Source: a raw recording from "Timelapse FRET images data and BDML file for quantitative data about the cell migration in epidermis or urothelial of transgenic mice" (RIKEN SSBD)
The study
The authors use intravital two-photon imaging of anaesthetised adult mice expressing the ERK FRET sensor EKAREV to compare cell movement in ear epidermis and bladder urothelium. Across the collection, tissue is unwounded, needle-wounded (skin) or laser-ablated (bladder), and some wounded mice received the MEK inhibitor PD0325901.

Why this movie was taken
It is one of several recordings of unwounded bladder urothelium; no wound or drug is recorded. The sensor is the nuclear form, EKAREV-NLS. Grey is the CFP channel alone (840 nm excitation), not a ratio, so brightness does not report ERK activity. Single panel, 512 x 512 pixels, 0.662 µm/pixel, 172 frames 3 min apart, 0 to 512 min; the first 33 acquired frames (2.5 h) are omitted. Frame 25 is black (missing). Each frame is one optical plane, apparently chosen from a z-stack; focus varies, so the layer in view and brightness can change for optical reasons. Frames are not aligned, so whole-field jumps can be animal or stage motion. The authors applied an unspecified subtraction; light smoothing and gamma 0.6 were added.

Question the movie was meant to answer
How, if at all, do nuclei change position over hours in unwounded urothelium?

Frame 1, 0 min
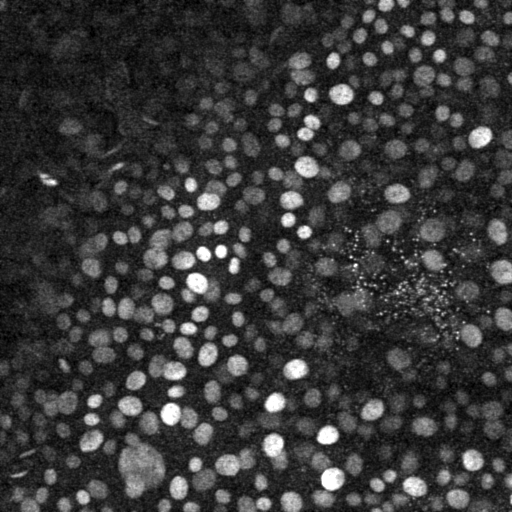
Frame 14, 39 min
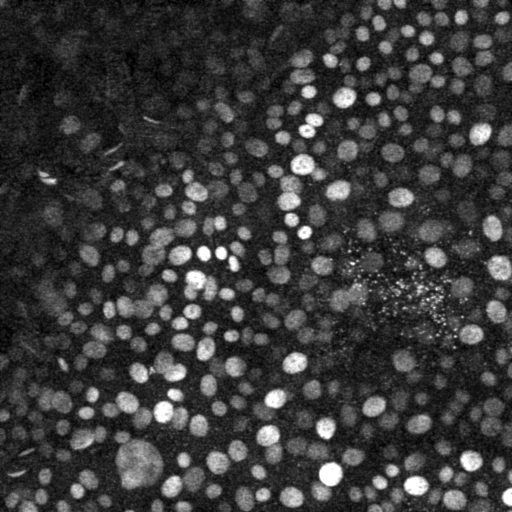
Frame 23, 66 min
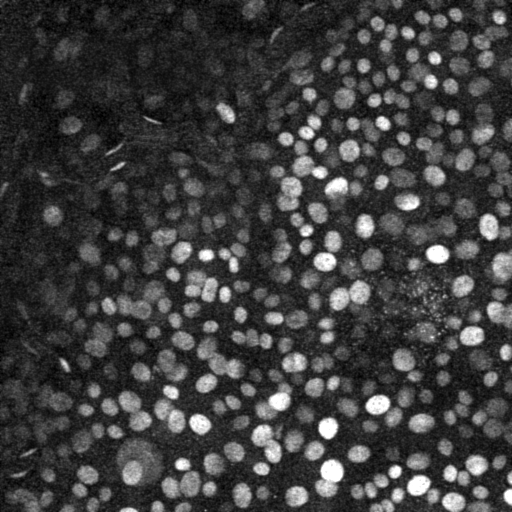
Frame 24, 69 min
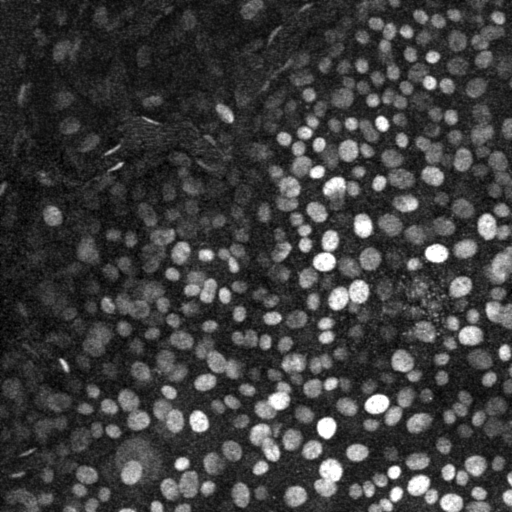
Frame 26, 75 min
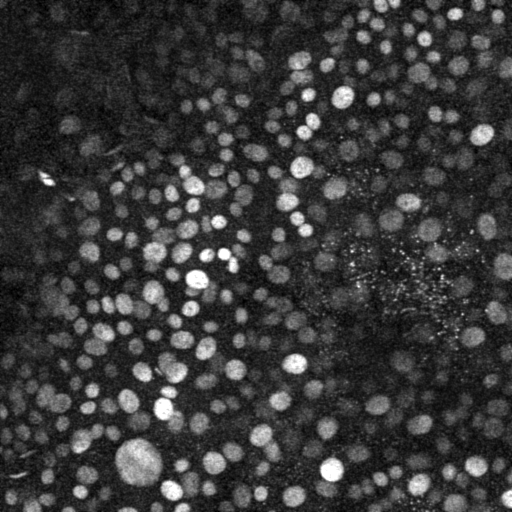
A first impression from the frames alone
One solitary giant nucleus, about 30 µm across, among nuclei of 8-15 µm. A smooth, finely textured disc with dark nucleolus-like spots is sharp from about 75 to 159 min. It dims as the section moves stromaward, and a blurred glow still seems to mark its place past 300 min. It is about twice the diameter of the other large nuclei and nothing similar appears elsewhere in the field. Umbrella cells are known to be often polyploid, but if this were ordinary, several might be expected over a field about 340 µm wide. Possible readings are a rare extreme-ploidy umbrella cell, a swollen or senescent cell, a cell-in-cell structure (a smaller nucleus lies within its outline at 66 min and another from 201 to 249 min), or a cell with the sensor spread through its cytoplasm.

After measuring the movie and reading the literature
One giant nucleus in a resting mouse bladder
In the lining of an uninjured mouse bladder, one cell, apparently near the inner surface, carries a single smooth nucleus about 30 micrometres wide, roughly 1.5 to 2 times the width of the largest other clearly outlined nuclei in four movies; why it is so large was not tested.

The deciding tests cannot be run here: there is no DNA stain, z-stack, membrane or uroplakin, so ploidy, thickness and cell type are untested. The claim kept is narrow: one nucleus, in one of four unwounded movies, is about 30 µm wide.

The bladder lining has small basal cells, intermediate cells, and umbrella cells on top that are reported to be polyploid with very large nuclei. In sharp planes this object measures 29.7-30.8 µm; the next largest clean nucleus in the same frames is under 17 µm. Its edge is 2.0-2.6 µm wide and its size holds at 30.1 ± 0.6 µm over 35 frames. Among 35,055 detections in frames 1-120, every non-edge object above 20.5 µm was this one. Twenty further hits touched the image edge and cannot be sized.

Focus separates several readings. When the disc is sharp it has fine texture, a few dark spots and no nucleus inside; smaller nuclei appear within its outline only as it dims, at different places. They lie in a deeper layer, which argues against cell-in-cell. No normal nucleus is seen inside it, which argues against leaked sensor. Its brightness follows a depth proxy computed without its own region (Spearman 0.96), which supports a luminal position, though the reference frame was chosen when it was bright.

The other movies set the comparison. The nuclear-sensor movies gave 17,231 and 42,870 detections and no comparable nucleus; one elongated 20.5 µm object in the second was not viewed. The cytoplasmic-sensor movie reaches 20.1 µm in large surface cells, but the hole finder recovers only 31 of 51 pasted 30 µm discs, so absence there is weaker evidence. Luminal sampling differs between movies; no frequency can be given.

The best explanation is one umbrella-layer nucleus of unusual size, most likely from extra polyploidy (about 0.55). A flattened or swollen nucleus (about 0.25) or earlier fusion (about 0.1) remains possible. CFP reports sensor, not DNA, so the high in-plane signal does not settle this. No projection was used, and smoothing or gamma cannot make a 30 µm disc; the authors' subtraction is undocumented.

The record is silent and the dataset's paper was not found. The nearest paper opened, PMC11822673, already describes large polyploid umbrella nuclei; what remains new is only this one nucleus's size and persistence. PMC6351079 could not be opened and may include such cells. A z-stack with DNA and uroplakin stains would decide.

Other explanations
1) Swollen or flattened nucleus without matching extra DNA (about 0.25): cannot be tested; against swelling, size is constant over frames 26-60 and mean brightness is not diluted in sharp frames, but sensor import could refill it and thickness is unknown. 2) Several fused or stacked nuclei (about 0.1): one smooth ellipse with no seam while focus varied; earlier fusion cannot be excluded. 3) Cell-in-cell (below 0.05): no inner nucleus in the sharp frames viewed between 26 and 56; small nuclei appear at different places only as it blurs. 4) Sensor leaked through the cytoplasm (below 0.05): no normal-sized brighter nucleus inside in sharp frames; large surface cells in movie 20160811 are wider and irregular. 5) Blur or merger (below 0.02): edge 2.0-2.6 µm. 6) Senescence or pre-neoplasia: not testable, and compatible with any of these; senescence markers are reported in ordinary umbrella cells.

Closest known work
Nearest opened: PMC11822673 (passages): mouse umbrella cells have very large nuclei from polyploidy and show senescence markers lifelong; same cell class, no 30 µm outlier in the passages read. PMC5112504 (passages): same sensor and organ, umbrella cells with large nuclei; no outlier mentioned. PMC9296905 (passages): ploidy from DAPI in 3D; abnormal endoreplication of basal cells after cyclophosphamide plus ERK inhibition, and superficial cells with large nuclei or two nuclei; injured tissue. PMC13285946 (passages): commentary on polyploid senescent umbrella cells; no sizes. PMC9512885 (passages): superficial-cell marker; no sizes. PMC6351079, Wang et al. 2018 (tried, not open): known only through citations; its size and ploidy range could not be checked. Left as new: only the size of this one nucleus and its persistence in a living, unwounded bladder.

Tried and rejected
Cell-in-cell, leaked sensor and blur or merger: see rivals. Binucleate partner: no second nucleus of like size was found in the field; border nuclei remain open. Large-scale blob ranking in other movies gave weaker hits; those viewed looked like ordinary or paired nuclei. Motion: residual displacement of the giant 1.5 µm against a 4.6 µm median of 121 tracked nuclei over frames 26-60; n=1 with focus changes, not pursued. Results against or weakening the reading: dark-hole control only 31 of 51; 20 edge hits in the main movie; one 20.5 µm object in 20150219-3. Could the data handling produce it? Each frame is one selected plane, so no projection summed nuclei. Optical depth still overlaps layers: the smaller nuclei seen on the disc are such overlap. Smoothing of 0.7 px and gamma 0.6 alter edges by far less than 30 µm. The unspecified subtraction would not be expected to make one textured disc stable for many frames, but its details are unknown. Plane selection explains its coming and going, and the excerpt does not show how it arose.

